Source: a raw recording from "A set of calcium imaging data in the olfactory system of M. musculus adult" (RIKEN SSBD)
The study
In vivo two-photon GCaMP imaging of the adult mouse olfactory system (sensory neuron cell bodies, their axon terminals in glomeruli, and mitral/tufted cells), comparing activity during nasal airflow and during odors at several dilutions.

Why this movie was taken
It is one trial of many, not chosen for what it shows, and may be uneventful. A tracheotomized mouse receives artificial sniffing (one cycle per 0.6 s, inferred) and valeraldehyde 1:100 (inferred from the file label) for 12 s. GCaMP3 reports calcium in mitral/tufted cells, inferred to be dendrites in glomeruli. Both panels show the same 473 x 24 µm strip, 0.66 µm per pixel. Top: fluorescence in gray, lightly smoothed. Bottom: dF/F against the mean of 48-53 s, blurred 4 µm: black no change, red +30%, yellow +80%, white +150% or more, blue -25%, cyan -50%. There are 257 frames, 0.109 s apart, each the mean of 3 scans, from 48.0 to 75.8 s of an 81 s recording. Odor onset was not recorded; about 55 s is inferred from other trials. Motion and bleaching are uncorrected, and detector offset is not subtracted.

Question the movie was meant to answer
Does mitral/tufted fluorescence change around the odor exposure or with the sniff cycle, and if so where, when and in which direction?

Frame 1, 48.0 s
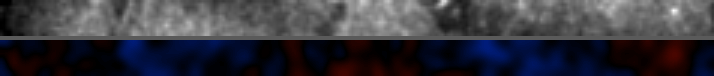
The apical dendritic tufts of mitral and tufted cells, the olfactory bulb's output neurons, probably fill this strip. In the mouse, each glomerulus collects axons from sensory neurons expressing one receptor type, and their glutamate excites the tufts of its mitral and tufted cells. Periglomerular and short-axon cells can restrain this drive locally or across glomeruli, and granule cells inhibit mitral and tufted cells through their lateral dendrites. GCaMP3 therefore reports calcium entering through synaptic receptors and voltage-gated channels; it can fall if tonic firing is suppressed.

Here the GCaMP3-bright neuropil forms patches some 60-80 µm wide, a plausible size for glomeruli (median effective diameter about 78 µm in adult mouse, PMC12686850), separated by darker gaps that may hold vessels or unlabelled periglomerular cells. A few small bright spots could be somata or dense dendrites.

Artificial sniffing keeps air moving through the nose, and airflow alone can drive some sensory neurons, mechanically or through residual odor. Valeraldehyde will test which glomeruli add excitation or suppression to that rhythm.

The network now appears to be at its pre-odor baseline: calcium sits slightly below its reference level in some patches and slightly above in others, with no strong glomerulus-wide response. One frame cannot separate sniff phase, spontaneous activity, small tissue movement and noise.

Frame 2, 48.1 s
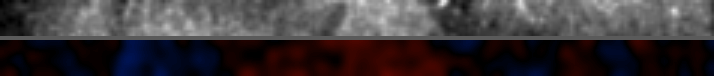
The mitral and tufted network is still at its pre-odor baseline. The tufts in the brightest central patch and the dimmer neuropil beside it now sit weakly above their reference level together, well under +30%, while the patch nearer the dark end of the strip stays slightly below. Because the rise is shared across a patch of glomerular size, a small airflow-driven input to those tufts is possible: sensory axons release glutamate together when air moves, and GCaMP3 can begin to brighten within about 0.1 s. If so, it should return every five or six frames, with the 0.6 s sniff.

A single step cannot establish that, and tissue movement with the sniff could look the same. The small raised area near the far end has already vanished, faster than GCaMP3 usually releases calcium (several hundred milliseconds in other work), so that one was probably noise or movement rather than a dendritic calcium signal.

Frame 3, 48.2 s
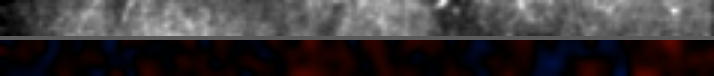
The mitral and tufted tufts remain at their pre-odor baseline, with no glomerulus strongly excited or suppressed. The weak rise shared by the central patch and its dimmer neighbour is already fading: calcium in the central tufts drops from about +6% to +2% of reference in one step, while the patch nearer the dark end comes back from about 4% below its reference level to zero.

These shifts are small, but noise in a glomerulus-wide average is only about 1%, and the tissue has moved less than half a micrometre, too little to change the evenly labelled central tufts this much. A brief calcium swing is therefore the better reading. The quick fading does not exclude airflow-driven input, because GCaMP3 can lose its signal over roughly 0.2 s (222 ms in beating cardiac cells, PMC4630588). The two patches changing in opposite directions would fit inputs reaching different glomeruli at different moments of the sniff. Weak positive signal has also reappeared near the far end, so that region probably flickers too. Only a change that recurs in the same glomerulus at the 0.6 s sniff interval would point to airflow driving these dendrites.

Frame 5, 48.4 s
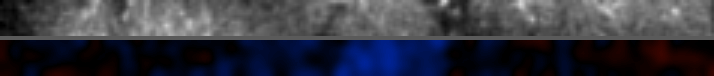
The mitral and tufted tufts of the central glomerulus are losing calcium signal together, still before the inferred odor onset. GCaMP3 there slips to about 4% below its reference level by 48.3 s, then to about 10% below by 48.4 s. The dip fills a patch nearly 70 µm wide and stops at the dark gap, as expected if one glomerulus's tufts share sensory input. The dimmer neuropil on its other side dips less, to about 4% below, while the far end stays weakly raised.

The tissue shifts sideways by only a fraction of a micrometre, which cannot darken a whole glomerulus, though a small focus shift is harder to exclude. Probably the tufts are in the trough between airflow-driven inputs, with calcium being cleared as sensory glutamate release wanes; periglomerular inhibition could contribute. Because the reference averages all sniff phases, a trough would read negative without true suppression.

The fading seen at 48.2 s was probably the beginning of this decline. Recovery and recurrence at 0.6 s would test that.

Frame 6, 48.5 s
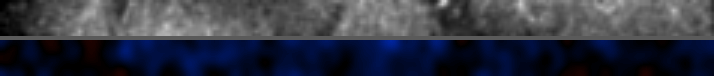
The central glomerulus's mitral and tufted tufts have begun to regain signal, while a shallower deficit now extends across much of the strip. GCaMP3 in the central patch has come back from about 10% below its reference level to about 6% below, with the side away from the dark gap recovering most. Meanwhile, the bright neuropil toward the dark end has slipped to about 6% below reference, and the far end has lost its weak rise.

Glomeruli could reach their sniff troughs at different times, since sensory inputs and local inhibition differ in latency. If so, the central tufts may be receiving their next airflow-driven glutamate now and should peak near 48.7 s.

The tissue hardly moves between these two steps, by roughly 0.15 µm, so sideways movement does not explain the dip. A focus shift cannot be excluded from one cycle, but it would not readily let one glomerulus recover while another is still falling.

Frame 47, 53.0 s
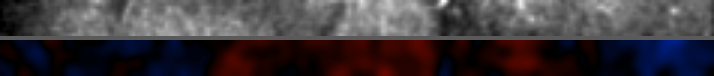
The mitral and tufted tufts are still at their pre-odor baseline, but they now show a clear rhythm at the sniff interval. GCaMP3 in the central glomerulus has reached a trough in every cycle since 48.4 s, usually 6-11% below reference, and has risen to about +5 to +9% in between, repeating every 0.60 s. In the last cycle it fell to about 11% below at 52.7 s and climbed to about +7% by 53.0 s. Airflow therefore probably drives these tufts without added odor, as in other work where most sensory-axon glomeruli locked to the sniff (PMC7378796).

Other glomeruli follow at about half that amplitude and later: the dim neighbour by about 0.05 s, the neuropil beyond the dark gap by about 0.12 s, and the bright patch toward the dark end by about 0.17 s, so it bottoms out near 52.9 s while the central tufts are already rising. Timing changes at patch borders, which fits sensory inputs of different latency, shaped by local inhibition; movement of the whole tissue would not readily do so. The far end instead wanders over seconds, between about -9% and +9%, perhaps through spontaneous activity or slow focus drift.

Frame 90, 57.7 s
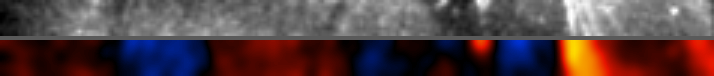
The mitral and tufted network has left its baseline abruptly: valeraldehyde probably reached the nose near 55.2 s, and some glomeruli are now excited while others are suppressed. GCaMP3 in a sharply bounded band of dendrite-like fibres, about 25 µm wide, starts rising at 55.2 s, passes +45% by 55.4 s and peaks near +75% at 56.1-56.6 s, about +90% in its brightest fibres. It then swings between about +53 and +70% through each sniff. The neighbour of the central glomerulus jumps to +28% on the first odor sniff and +37% on the second, then cycles between about +10 and +25-30%. The far end and a small soma-sized spot near the dark gap, possibly a tufted cell, also brighten, and the dim neuropil at the dark end rises by a steady 7-10%.

The patch toward the dark end slides to about 10% below reference over two seconds, and the strip just before the band to about 5-8% below. Their sniff swing shrinks from about ±3-4% to ±1%, holding calcium near its former trough. They have probably lost airflow-driven excitation, through lateral inhibition or less glutamate; elsewhere, suppressed tufts usually also showed reduced glutamate (PMC8059884).

The central tufts keep their rhythm slightly reduced, peaking near reference, so the neighbour is clearly a separate glomerulus.

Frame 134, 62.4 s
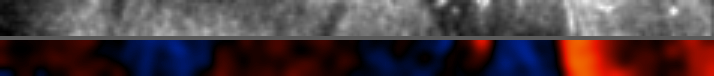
Valeraldehyde is probably still present, and the mitral and tufted network is holding the same pattern of excited and suppressed glomeruli, with the strongest response partly relaxed. The band still stands out sharply, but its GCaMP3 now runs at about +33 to +50% through the sniff, down from about +53 to +70%. Its ripple keeps the same size, near ±9%, so mainly the sustained part has declined. Sensory-neuron adaptation is a likely cause, since habituation after long odor exposure was traced to the periphery (PMC4585128). Bleaching may contribute, but the suppressed patch toward the dark end has become slightly less negative, which bleaching alone would not produce.

The neuropil beyond the band is less steady: it peaks near +28% at 59.0 s and falls to about zero at 61.8 s, slower than any sniff, so its drive or focus fluctuates.

Both suppressed areas stay about 5-10% below reference with little sniff swing, as expected from sustained inhibition or withdrawal of tonic input.

Airflow still paces the central tufts, which fall from about +3% at 61.9 s to about 11% below at 62.2 s, then begin recovering. Their neighbour declines about 0.1 s later from a raised level, about +14 to +2%, so both sniff timing and odor response mark it as separate.

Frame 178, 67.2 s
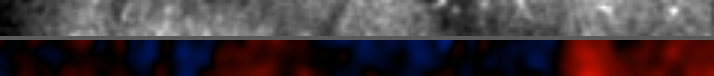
Valeraldehyde drive to the most excited dendrites is probably ending. GCaMP3 in the band was still near +40% at the sniff peak of 66.8 s, so the response had held with only modest relaxation since 62.4 s. It then falls steadily to about +18% by 67.2 s, below the troughs of about +25% in the preceding odor cycles, and shows no upswing although the next sniff is due. The small soma-like spot near the dark gap fades almost to reference over the same few frames.

More than halving in about 0.4 s fits GCaMP3 clearing after sensory axons stop releasing glutamate, and the inferred 12 s odor would end near 67 s. Stable landmarks argue against movement, but a rebound on the next sniff would contradict odor offset. The neuropil beyond the band had regained its response after 62.4 s, reaching about +26% near 63.9 s, and stays weakly raised now, so its input may outlast the band's.

Suppression persists toward the dark end and beside the band, loosening to about 3% below reference only in the last frame, too briefly to call release. The central tufts still follow airflow, reaching about 12% below reference near 67.0 s and then recovering.

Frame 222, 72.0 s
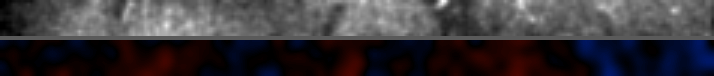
Valeraldehyde drive has ended, and the network has partly reversed its odor pattern. The band's GCaMP3 decays to about +4% by 67.7 s and to reference by 68.3 s, then stays near or slightly below it, as the neuropil beyond eventually does. This supports the odor offset proposed at 67.2 s. The central glomerulus's neighbour, raised during odor, also settles 2-3% below reference.

The two formerly suppressed regions overshoot instead, and promptly: both cross reference at about 67.3 s, reach about +8 to +11% on the first sniff after odor and average about +13% from 68.0 to 69.5 s. The patch toward the dark end then declines to about +6%, while dendrites between the dark gap and the band still peak near +18% at 71.0 s and +16% at 71.7 s. Their sniff swing returns with the rise. Bleaching cannot produce those increases. Probably inhibition has lifted or glutamate input has returned, leaving rebound excitability that lets each sniff drive these tufts harder. The slight undershoot of formerly excited glomeruli is no larger than baseline drift, so it needs no neural explanation.

Airflow still paces the central tufts, which fall from about +3% at 71.5 s to about 10% below at 71.9 s, then recover, so sniff coupling has outlasted the odor.

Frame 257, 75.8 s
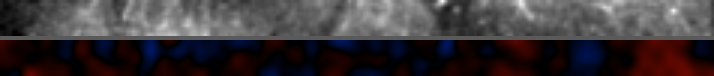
The mitral and tufted network has largely gone back to airflow-paced activity, although recovery from valeraldehyde is uneven. The central tufts fall to about 10% below reference at 75.4-75.5 s, then recover to about +3% by 75.7 s. The swing of about ±7.5% is close to its pre-odor size but sits some 4% lower, so bleaching or focus drift has been small there.

The patch toward the dark end has nearly lost its sustained overshoot, which averages only about 2% after 74 s: it swings from about +6% at 75.3 s to about 5% below at 75.6 s. It again bottoms out just after the central tufts, by the same 0.17 s or so as before the odor, suggesting that its sensory input and local inhibition have regained their usual timing.

Dendrites between the dark gap and the band still average about +6%, peaking near +11% at 75.2-75.3 s and returning to about +3% in each trough, so probable disinhibition or heightened excitability outlasts odor by several seconds. The band remains slightly below reference. Neuropil beyond it jumps to about +8% at 75.8 s, its highest value since about 70 s, but in this unsteady region a single rise could be a focus shift.

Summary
Sensory axons responding to airflow or odor excite the mitral and tufted tufts of their glomerulus, and local interneurons shape the result. Before odor, the central tufts swung about 8% above and below reference every 0.60 s, probably through airflow-driven glutamate release; other glomeruli followed at half that size and up to 0.17 s later.

Valeraldehyde then split the network. GCaMP3 in the band rises abruptly near 55.2 s, peaks near +75% at 56.1-56.6 s (about +90% in its brightest fibres), and relaxes to about +40% at the sniff peak of 66.8 s. It falls from about 67 s and reaches reference near 68.3 s, so the response lasted close to the 12 s odor. The central glomerulus's neighbour reached +37% and relaxed sooner. Meanwhile, the strip beside the band and a patch toward the dark end stayed about 5-10% below reference with their sniff swing nearly gone.

From 67.3 s both overshot, averaging about +13% between 68 and 69.5 s; the strip beside the band was still raised at 75.3 s. The central tufts kept following airflow throughout.

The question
Yes, mitral/tufted fluorescence changes with both odor and sniffing, in a direction that depends on the glomerulus. Excitation begins at 55.2-55.3 s in the band, the central neighbour, the far end and weakly in the dim neuropil at the dark end. Two regions are suppressed over the same period, then overshoot from 67.3 s.

Sniff-paced swings run through the whole movie in the central tufts, and during odor the band carries a ripple of about ±9% and the neighbour about ±6 to ±11%. The 0.60 s period matches the inferred sniff. Sideways movement at that rhythm is about 0.1 µm, too small to explain the swings, and their timing changes at glomerular borders; a focus shift cannot be fully excluded. Three other trials with this odor show the same layout, lags and offset near 67.1-67.3 s, though the band's peak varies from +52 to +80%. Because detector offset is not subtracted, true percentages are probably larger.

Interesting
First, the suppressed tufts stayed near their baseline sniff trough with the rhythm flattened from about ±4 to ±1%, then rebounded. That looks like loss and return of airflow-driven excitation as much as lateral inhibition. In other work suppressed tufts usually also showed reduced glutamate (PMC8059884), yet suppression survived GABA-B block (PMC8578712), arguing against that form of presynaptic inhibition as its main cause. I am fairly sure of the sequence, less of the cause. Blank-air trials, glutamate imaging and local GABA-A block would separate these.

Second, the central tufts followed airflow with little odor response, and each glomerulus kept its own delay. Their sensory neurons may be mechanosensitive, with different latencies. My confidence is high for the delays and low to moderate for the cause. Varying clean-air flow and recording the sniff valve would test this.

Third, the band's sustained level fell from about +60 to +36% while its ripple stayed the same size, so each sniff's increment resisted the decline. Adaptation of a tonic input could do this; indicator nonlinearity could too. My confidence is low. Imaging the sensory axon terminals at the same rate would help. The band's final deficit of about 3% is no larger than drift.

